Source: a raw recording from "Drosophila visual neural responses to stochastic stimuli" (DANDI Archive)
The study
The authors alter ion channel expression in single cell types of the fly motion-detection circuit and ask how the timing of excitatory and inhibitory inputs to the direction-selective T4 (light edges) and T5 (dark edges) cells sets speed tuning. T4 is excited by Mi1 and Tm3 and inhibited by Mi4 and the amacrine cell CT1.

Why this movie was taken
It is one of many recordings of visual responses in identified cell types, in control and manipulated flies. This is a control female with no manipulation listed (Mi4_GC6f). Mi4 neurons in the optic lobe of the living fly express GCaMP6f, brighter when calcium rises, imaged by two-photon at 930 nm. There is one fluorescence panel. The session used visual stimuli, but what was shown during this clip, and when, is not stored. The clip is an excerpt (raw frames 5697-6476 of 11369), so 0 s is not the session start. Four raw frames are averaged per movie frame, about 0.31 s apart, for 59.69 s, assuming the stated 13 Hz; another header says 3 Hz, taken as an error. Frames appear already motion-corrected, which can leave jumps or black margins; bleaching is uncorrected. Smoothing is 1 px, contrast fixed, scale and orientation unknown. Horizontal stripes or uniform flicker are probably stray stimulus light. The excerpt was not chosen for its content and may be uneventful.

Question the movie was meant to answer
Does the calcium signal of Mi4 neurons change over time during a visual stimulation session in a control fly and, if so, where and with what time course?

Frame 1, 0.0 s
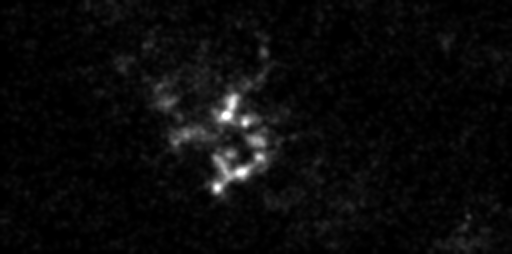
Mi4 neurons are columnar cells of the fly medulla, roughly one per point in visual space, and here the imaging plane cuts through a small group of their neurites. In other work, Mi4 is GABAergic and depolarises to light increments with a slow, sustained response, then releases GABA onto T4 dendrites in the proximal medulla. There it arrives from one side of the T4 receptive field, offset from the Mi1 and Tm3 excitation, so its timing helps set which direction and speed T4 prefers. When Mi4 depolarises, voltage-gated channels should let calcium in, and GCaMP6f reports that entry with a smoothing of a few hundred milliseconds. The recording therefore asks how calcium in unmanipulated Mi4 processes rises and falls under visual drive.

At this moment several processes stand out as bright, bead-like swellings joined by thin branches, probably boutons or arbor varicosities, while neighbouring neurites are dim and most of the surrounding neuropil is dark. The swellings may hold higher calcium, but they may equally contain more cytoplasm and indicator or lie better in focus; one frame cannot separate these. It also cannot identify the medulla layer or tell whether a stimulus is on, so this serves only as a reference for later changes.

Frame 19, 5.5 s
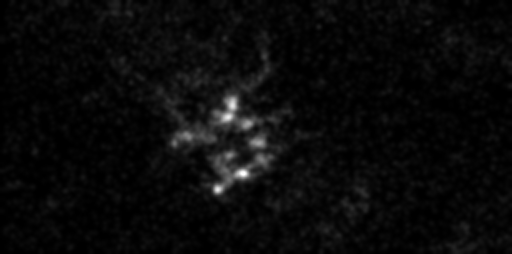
Mi4 calcium wavers without a common direction until 4.6 s, then falls across the whole group of neurites. The lower boutons and ring beads gain about a quarter between 2 and 3 s, while the upper cluster loses about a quarter by 2.5 s and regains it by 4.6 s. From 4.6 to 5.5 s everything drops together: the upper cluster, side branch and lower boutons by a fifth to a third, and the neighbouring patch of neurite by more than a third. The lower boutons stay visible only because they start out brightest.

A shared fall within a second suggests that Mi4 depolarisation has eased, so fewer calcium channels are open and pumps are clearing calcium. The patch may lose most because it belongs to another Mi4 cell or a more strongly responding part of this one, or because a process near the edge of the focal plane is more sensitive to small movements. The beads keep their places, which favours calcium, but the fall rests on the last moments only; whether it lasts will help decide.

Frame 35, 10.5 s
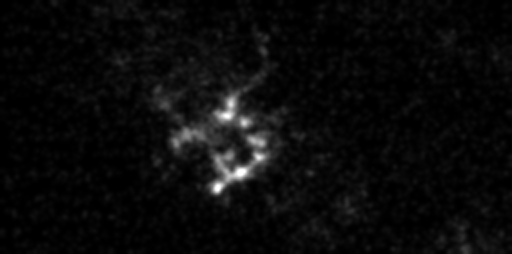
Mi4 calcium dips for several seconds and then returns abruptly across the arbor. The fall at 5.5 s is interrupted by a brief partial recovery at 6.2 to 6.5 s, then deepens to a low at about 8.0 s, when the ring beads and lower boutons have lost about half their signal since 4.6 s and the upper cluster about a third. Between 9.2 and 9.8 s the signal climbs in all of them and in the side branch, and the lower arbor is about three quarters brighter than in the trough. The neighbouring patch, nearly lost since 6 s, also returns by 9.5 s.

A common loss and a fast common return fit a graded voltage change: as Mi4 becomes less depolarised, calcium channels close and clearance wins; renewed depolarisation lets calcium back in. In other work light increments depolarise Mi4, so a change in luminance could drive this, though the stimulus here is unknown. The arbor keeps its layout and relative pattern through the dip, which favours calcium over a focal shift. The boutons' larger swing may reflect more calcium channels at output sites, but that is a guess. One cycle does not establish a visual response.

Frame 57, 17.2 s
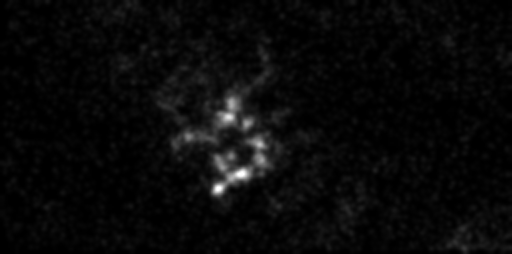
Mi4 calcium holds at a raised level for about five seconds and then eases everywhere. The swellings dip briefly at 11.7 s, brighten to a modest high at 13.8 to 14.2 s, then decline to 17.2 s, by about a quarter in the ring, lower boutons and upper cluster. A held level with a gradual decline could mean that depolarisation was sustained and then withdrawn, with calcium entry first matching clearance and then falling behind it. That suits the sustained responses known for Mi4 (PMC12672718), though the stimulus is unknown.

The side branch takes part in this decline, losing more than a third of its signal between 14.5 and 17.2 s, and the neighbouring patch loses more than half. Their larger fractional falls suggest a stronger calcium swing there, or that these thinner processes contain less resting signal to mask it. They may belong to a neighbouring Mi4 cell viewing another point in space, but falling together with the main arbor points to shared drive.

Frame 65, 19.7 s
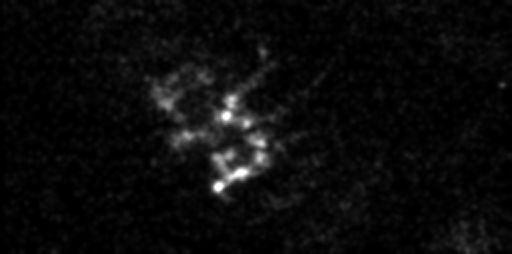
Mi4 calcium rises sharply at the end of this interval, in the main arbor and even more in the neurite patch beside it. The arbor stays low from 17.5 to 18.8 s apart from a brief recovery at 18.5 s, then brightens together by 19.4 s and further at 19.7 s, when the ring and lower boutons are about 40% above their low. The patch roughly triples within a second, from barely above background to a wide, looped arbor.

Such a fast, shared rise fits renewed depolarisation, with calcium entry outpacing clearance. If the patch belongs to another Mi4 cell, its near-simultaneous brightening would reflect common input, such as a light increment spanning both columns. The rise starts about 10 s after the recovery at 9.2 to 9.5 s and involves the same neurites, so a repeated stimulus is one possible explanation, though two rises cannot establish a rhythm. The arbor's stable layout argues against a large focal shift. Fine strands also become visible on the arbor's other side at 19.7 s, and these may be thin Mi4 processes sharing the rise or an effect of slight movement.

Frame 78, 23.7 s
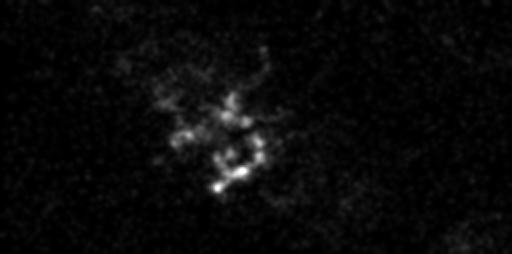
Mi4 calcium eases back slowly and unevenly after the rise at 19.4 to 19.7 s. The upper cluster stays high at 20.3 s but is clearly weaker by 20.9 s. The lower boutons hold through 21.5 s, then soften modestly by 22.5 s. The neighbouring patch stays near twice its usual level until about 21.5 s and has lost almost half of that by 23.7 s.

GCaMP6f's own decay is too quick to explain a fall spread over several seconds. If the change is calcium, the neurites probably stayed partly depolarised, with channel entry declining gradually against clearance. That would fit the slow, sustained responses known for Mi4, but without stimulus timing it cannot be called a light response.

The parts differ in time course: the upper cluster gives a brief peak, the lower boutons and patch a plateau of about two seconds, and the side branch little change, still near its 19.7 s level at 23.7 s. One calcium change shared by all does not describe this. Differences in channel density, clearance or input between parts of the arbor, or a second cell, could produce it, and a slight tissue tilt is not excluded.

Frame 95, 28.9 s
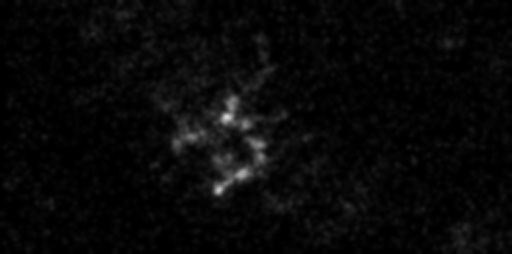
Mi4 calcium falls to a low that lasts until the end of this interval, broken by one short partial recovery. The ring beads and lower boutons drop from 24 s to a trough at 25.5 to 25.8 s, about 40% below where they began. They recover only partly at 26.8 to 27.1 s and then return to a similar low by 28 to 28.9 s. The upper cluster recovers more fully at 26.8 to 27.1 s before it too declines. As in the trough around 8 s, a common loss with preserved layout fits reduced depolarisation, with calcium entry below clearance; the short recovery could be a small, brief return of drive or a slight movement.

The side branch and neighbouring patch join the decline. The side branch stays fairly low, while the patch holds near its average at 27 s and reaches its faintest level by 28.9 s. All the neurites are therefore low together at the end, as they were at about 8.5 and 18.8 s, just before the two earlier shared rises. This resembles the low part of a repeating cycle, though the cause is not visible.

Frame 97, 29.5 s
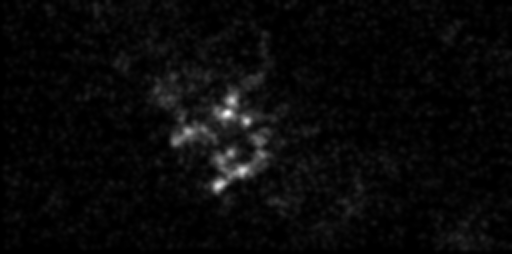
Mi4 calcium turns upward at 29.2 s, ending the long low. Within about 0.6 s the neighbouring patch gains about 75% and the side branch about 40%, while the upper cluster and the lower arbor gain about a fifth. The patch and side branch change well beyond their usual frame-to-frame variation, and this beginning falls about 10 s after the shared rise at 19.4 s and 20 s after that at 9.2 s. Renewed depolarisation, with calcium entry again exceeding clearance, is the simplest explanation, and the spacing hints at a repeated input, which could be visual.

The rise is not yet uniform. A compact bead strengthens on the ring's inner side while the outer ring beads are still dim at 29.5 s, and the whole arbor is slightly displaced in that frame. Brief tissue movement may therefore distort this one moment. The side branch's rise alongside the patch suggests that they share drive, or that they are parts of one cell.

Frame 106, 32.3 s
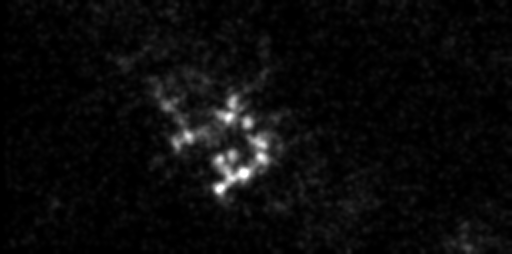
Mi4 calcium rises in two steps. The first completes by 29.8 to 30.2 s: the upper cluster, side branch and neighbouring patch are all well above their 28.9 s low, while the lower boutons recover only partly. After easing at 30.5 to 31.1 s, the lower boutons and ring beads climb to their strongest at 32.3 s, and the side branch and patch strengthen again with them.

The upper cluster behaves differently: it is high at 30.2 s, low from 31.1 to 32.0 s, and returns close to its earlier level only at 32.3 s. If the two parts belong to one small Mi4 cell, voltage should spread between them with little loss, so the difference could lie in local calcium channels or clearance, in different cells, or in slight tissue tilt. The delayed climb of the lower boutons makes this recovery slower than those at 9 and 19 s, perhaps because depolarisation developed more gradually.

A thin strand seems to join the side branch to the neighbouring patch by 32.3 s, and both brighten together. They may be one cell's process, though overlap could look the same.

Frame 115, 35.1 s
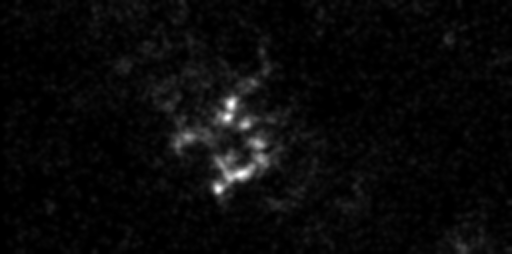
Mi4 calcium drops quickly from the 32.3 s high, partly recovers, and then begins to fall in the outlying neurites. The ring beads lose about a third by 32.9 s and the lower boutons 10 to 20%; the upper cluster is lowest at 33.2 s. All partly recover by 34.2 s. A small loss and return of depolarisation could do this. The lower boutons may seem steadier because they are near the display's upper limit at the peak, which hides part of their fall.

Between 34.2 and 35.1 s the side branch loses about a fifth, and the neighbouring patch is only half as bright as at 32.3 s, while the ring and lower boutons ease more gently and the upper cluster holds. The patch and side branch may therefore lose drive, or clear calcium, earlier than the main arbor. If these are all parts of one compact cell, such timing differences would have to arise from local calcium handling; separate cells or slight tilt are alternatives. The strand joining the side branch to the patch fades as both dim, so its disappearance says little about whether they are continuous.

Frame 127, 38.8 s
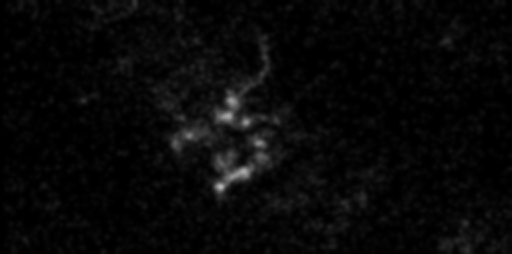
Mi4 calcium falls to a low across the group of neurites and stays there. The lower boutons and ring beads drop to about 0.7 of their 35.1 s signal by 36.6 s, recover slightly until 37.8 s, then fall again to about 0.6 by 38.8 s. The side branch and neighbouring patch have been dim since about 35.5 s. The upper cluster holds longer, with a small rebound at 36.3 s, and drops from 38.2 s. Reduced depolarisation, with channel entry below clearance for several seconds, could explain a low shared this widely. The same neurites were low together before each earlier shared rise.

The strand leaving the upper cluster keeps its signal, and so stands out as a thin, continuous neurite by 38.8 s while the swellings dim. A general loss of light would have dimmed it too. It is probably a connecting process in which calcium changes little, as might be expected away from synaptic swellings, although a slight axial shift that favours it is not excluded.

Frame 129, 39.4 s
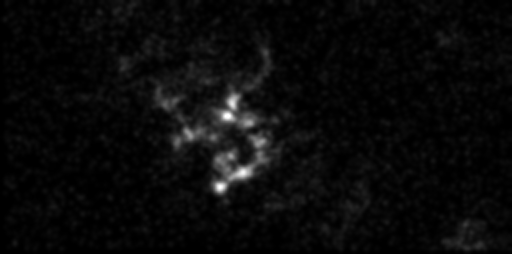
Mi4 calcium climbs across the whole group of neurites within about 0.6 s, ending the low. By 39.4 s the upper cluster and lower boutons are about 50% brighter than at 38.8 s, the side branch about 40%, and the neighbouring patch about double. Their shared timing and stable layout fit renewed depolarisation, with calcium entry outpacing clearance; GCaMP6f can follow a rise this fast.

This is the fourth such shared rise, after those beginning near 9.3, 19.1 and 29.3 s, so they recur about every 10 s. A recurrence this even suggests an externally timed input, and alternating light and dark is a reasonable guess because light increments depolarise Mi4 in other work. Stimulus timing is not known, however.

The patch again becomes a forked process, with a thin strand running from it to the side branch, so they may belong to one cell, though overlap remains possible. The strand leaving the upper cluster shows no matching climb: it dips at 39.1 s and is back near its earlier level at 39.4 s. The rise is thus confined to the beaded parts.

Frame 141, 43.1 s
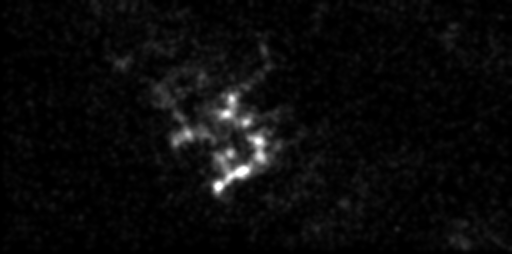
Mi4 calcium continues to build in the lower arbor after the climb at 39.4 s and stays raised. The ring beads are still weak at 39.7 s, then rise with the lower boutons through 41.2 s; after a single brief dip at 42.2 s both reach a high at 42.8 to 43.1 s. Sustained depolarisation could keep calcium entry at or above clearance for several seconds, which would suit Mi4's slow responses. The lower boutons are at the display limit for much of this time, so their true rise may be larger than it looks.

The upper cluster reaches its level at once and does not build: it softens by about a fifth at 42.2 to 42.5 s and is back by 43.1 s. Faster adaptation or clearance there, a second cell, or slight tissue tilt could explain the difference.

The neighbouring patch peaks at 40.3 s and then eases, but remains well above its level in the low at 38.8 s. It therefore stays raised with the main arbor rather than flashing briefly. The strand between it and the side branch recurs at 41.2, 42.5 and 43.1 s, which makes a real connection more likely, though overlap is not excluded.

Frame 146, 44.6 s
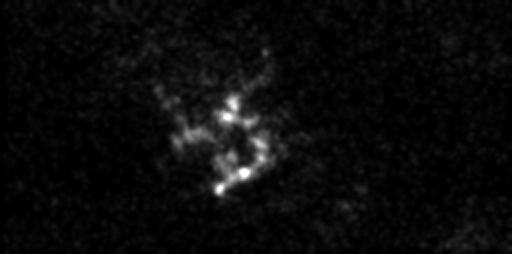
Mi4 calcium stays raised, with no shared rise or fall. The lower boutons and ring beads lose some of their 43.1 s high, about 15% by 43.7 s, and then hold, while the upper cluster gains about 10% at 44.3 to 44.6 s. The side branch barely changes. Steady partial depolarisation, with calcium entry close to clearance, would explain a level held for five seconds after the climb at 39.4 s. The small opposite trends in the upper cluster and ring could come from local differences in calcium entry and clearance, or from slight tissue tilt; the changes are too small to separate these.

The neighbouring neurite looks like a short beaded strand running toward the side branch at 44.6 s, but its overall signal is no higher than at 43.4 s. It has eased slightly, not brightened anew. Its reappearance along the same path is still modest support for one continuous process.

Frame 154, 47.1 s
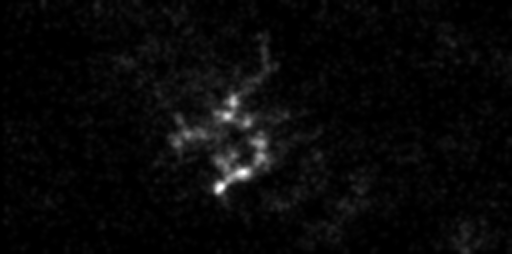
Mi4 calcium holds near its raised level until about 46.2 s and then falls together across the arbor. The upper cluster stays strong, and the outer ring beads firm up by 46.2 s; by 47.1 s the upper cluster has lost nearly 30%, the ring and lower boutons about 20%, and the neighbouring neurite more than a third. A loss of depolarisation, with channel entry falling behind clearance, explains a decline that is simultaneous in all these parts. It comes about seven seconds after the climb at 39.4 s, so the raised state lasted far longer than GCaMP6f's own decay and indicates sustained calcium entry. The lower boutons lose least, perhaps because they start near the display limit.

The strand leaving the upper cluster is plain throughout, peaks at 46.5 s and has begun to weaken by 47.1 s as the cluster dims. It does not gain what the cluster loses, so a focus exchange between them does not account for the fall. The neighbouring neurite joins the side branch again at 45.8 to 46.2 s and then is nearly lost, adding modest support for one continuous process.

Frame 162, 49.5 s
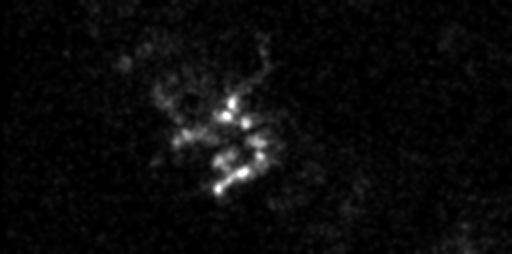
Mi4 calcium rises across the whole group of neurites at the end of this interval, after staying low through 48.9 s. The lower boutons, ring beads and neighbouring neurite remain near their minimum from 47.4 to 48.9 s, while the upper cluster recovers early, by 48.0 s. At 49.2 to 49.5 s all brighten: the lower arbor by about half, the side branch by about a third, and the neighbouring neurite more than doubles into a wider, looped patch reaching toward the side branch. Renewed depolarisation and calcium entry fit this common step in beads that keep their places.

Shared rises have now begun near 9.3, 19.1, 29.3, 39.1 and 49.0 s, an interval of about 10 s that varies by only a few tenths of a second. An intrinsic fluctuation would seldom be this even, so a repeated stimulus is the likeliest cause, such as alternating light and dark, although stimulus timing is not stored. Another rise near 59 s would support it. The upper cluster's earlier recovery shows that not all of the arbor follows this timing equally.

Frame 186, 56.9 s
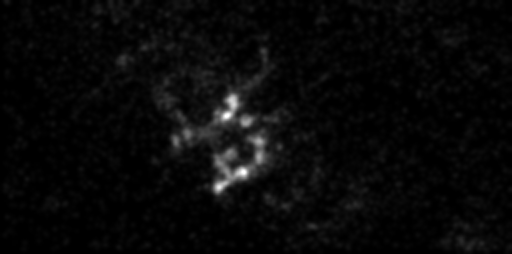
Mi4 calcium stays raised for about six seconds after the 49.5 s climb and then falls. The lower boutons and ring peak at 50.2 s, sag by about a quarter at 51 s, recover and remain moderately high until 55.7 s before weakening by 56.9 s. The upper cluster has its own course: it sags to a low at 53.2 s, recovers at 54.2 s and flares for less than a second at 55.7 s, when the lower arbor gains slightly too. This short flare comes late in the raised period, so it does not replace the slower 10 s recurrence. A second burst of input or local calcium entry could cause it, or slight movement.

The most marked change is in a farther swelling beyond the neighbouring neurite. It brightens about fourfold above its usual level at 51.1 s and fades over the next two seconds, while the main arbor does not peak with it. It may belong to another Mi4 cell viewing a different point in space, activated separately, though a bead moving briefly into focus could look similar. The neighbouring neurite stays raised until 54.2 s, reaching the side branch as a beaded strand at 52.0 s, and is faint by 55.1 s.

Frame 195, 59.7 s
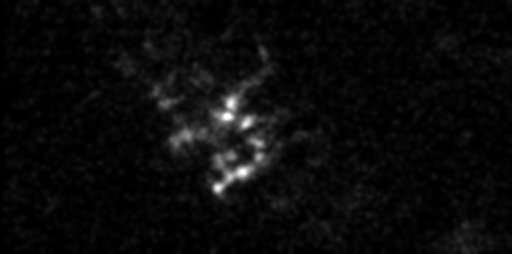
Mi4 calcium dips and then rises again across the arbor just as the clip ends. The swellings are low from 57.5 to 59.1 s. By 59.7 s the upper cluster is about 40% and the lower arbor about 20% brighter than at 58.8 s, and the neighbouring neurite, nearly absent during the low, has doubled. The side branch gains a little. Renewed depolarisation, with calcium entry outpacing clearance, fits this, and the arbor's layout is unchanged.

The rise begins near 59.1 s, close to the time predicted from the earlier ones. Shared rises near 9.3, 19.1, 29.3, 39.1, 49.0 and 59.1 s are 9.8 to 10.2 s apart, each preceded by about two seconds or more at a low level. Such even timing is best explained by a repeated stimulus that depolarises Mi4 for several seconds in each cycle. Alternating light and dark is a plausible form, since other work finds that Mi4 responds to light increments, but neither the stimulus nor its timing is recorded, and the clip ends before this rise can be followed.

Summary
Mi4 neurons are columnar, GABA-positive medulla cells that contact the base of T4 dendrites (PMC6338461). In other work they respond to light increments in a sustained way (PMC12672718), and their inhibition helps set T4's direction and speed preference. Depolarisation should open calcium channels, and GCaMP6f reports the balance of entry and clearance.

Here, a few Mi4 processes keep a bright, beaded arbor whose signal follows a cycle of about 10 s, with no net trend in the main arbor over the minute. Shared rises begin near 9.3, 19.1, 29.3, 39.1, 49.0 and 59.1 s, 9.8 to 10.2 s apart. The signal usually stays raised for about five to seven seconds, though less evenly after 19 and 29 s, then falls to a low lasting about two seconds or more. The arbor's relative pattern is almost as similar 46 s apart as in neighbouring frames, and nearby background does not follow the cycle, so the cycle is better explained by calcium than by focus or overall brightness. Small movements still affect single moments.

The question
Yes: the calcium signal changes over time, and with a regular time course. Rises take about 0.3 to 1 s, except for the slower recovery of the lower arbor from 29 to 32 s. Falls are less sharply timed, beginning about five to seven seconds after most rises. In the low part of the cycle the neighbouring neurite loses about half its raised signal, the ring and lower boutons about 30%, the side branch about 25% and the upper cluster only about 13%; the strand leaving that cluster shows almost no cycle. Clipping at the display limit means the bouton swings are, if anything, underestimated. Four other control Mi4 recordings also show a signal recurring about every 10 s. A repeated visual stimulus is therefore the likeliest driver, but its form and timing are not stored, so response latency and polarity cannot be given.

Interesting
Mi4 calcium holds for several seconds in each cycle, much longer than GCaMP6f's decay. This would fit a sustained response to a light step lasting about half the cycle. I am fairly confident of the recurrence and less so of light as its cause. Aligning the full session to stimulus logs would test it.

The upper cluster follows the cycle weakly and sometimes peaks again near the end of the raised period (4.6, 14.2 and 55.7 s), whereas the ring and lower boutons hold a plateau. Local differences in calcium channels or clearance, a second cell or slight tilt could explain this. Confidence is low. Volume imaging with a voltage indicator and a presynaptic marker would help.

The neighbouring neurite rises with the main arbor every time and repeatedly meets the side branch along one path. It could be part of the same cell or a neighbouring column's Mi4 under shared drive. A farther swelling brightens about fourfold once, at 51.1 s, out of step with the main arbor's own peaks; it may be another cell, or a bead entering focus. Sparse multicolour labelling would settle both.

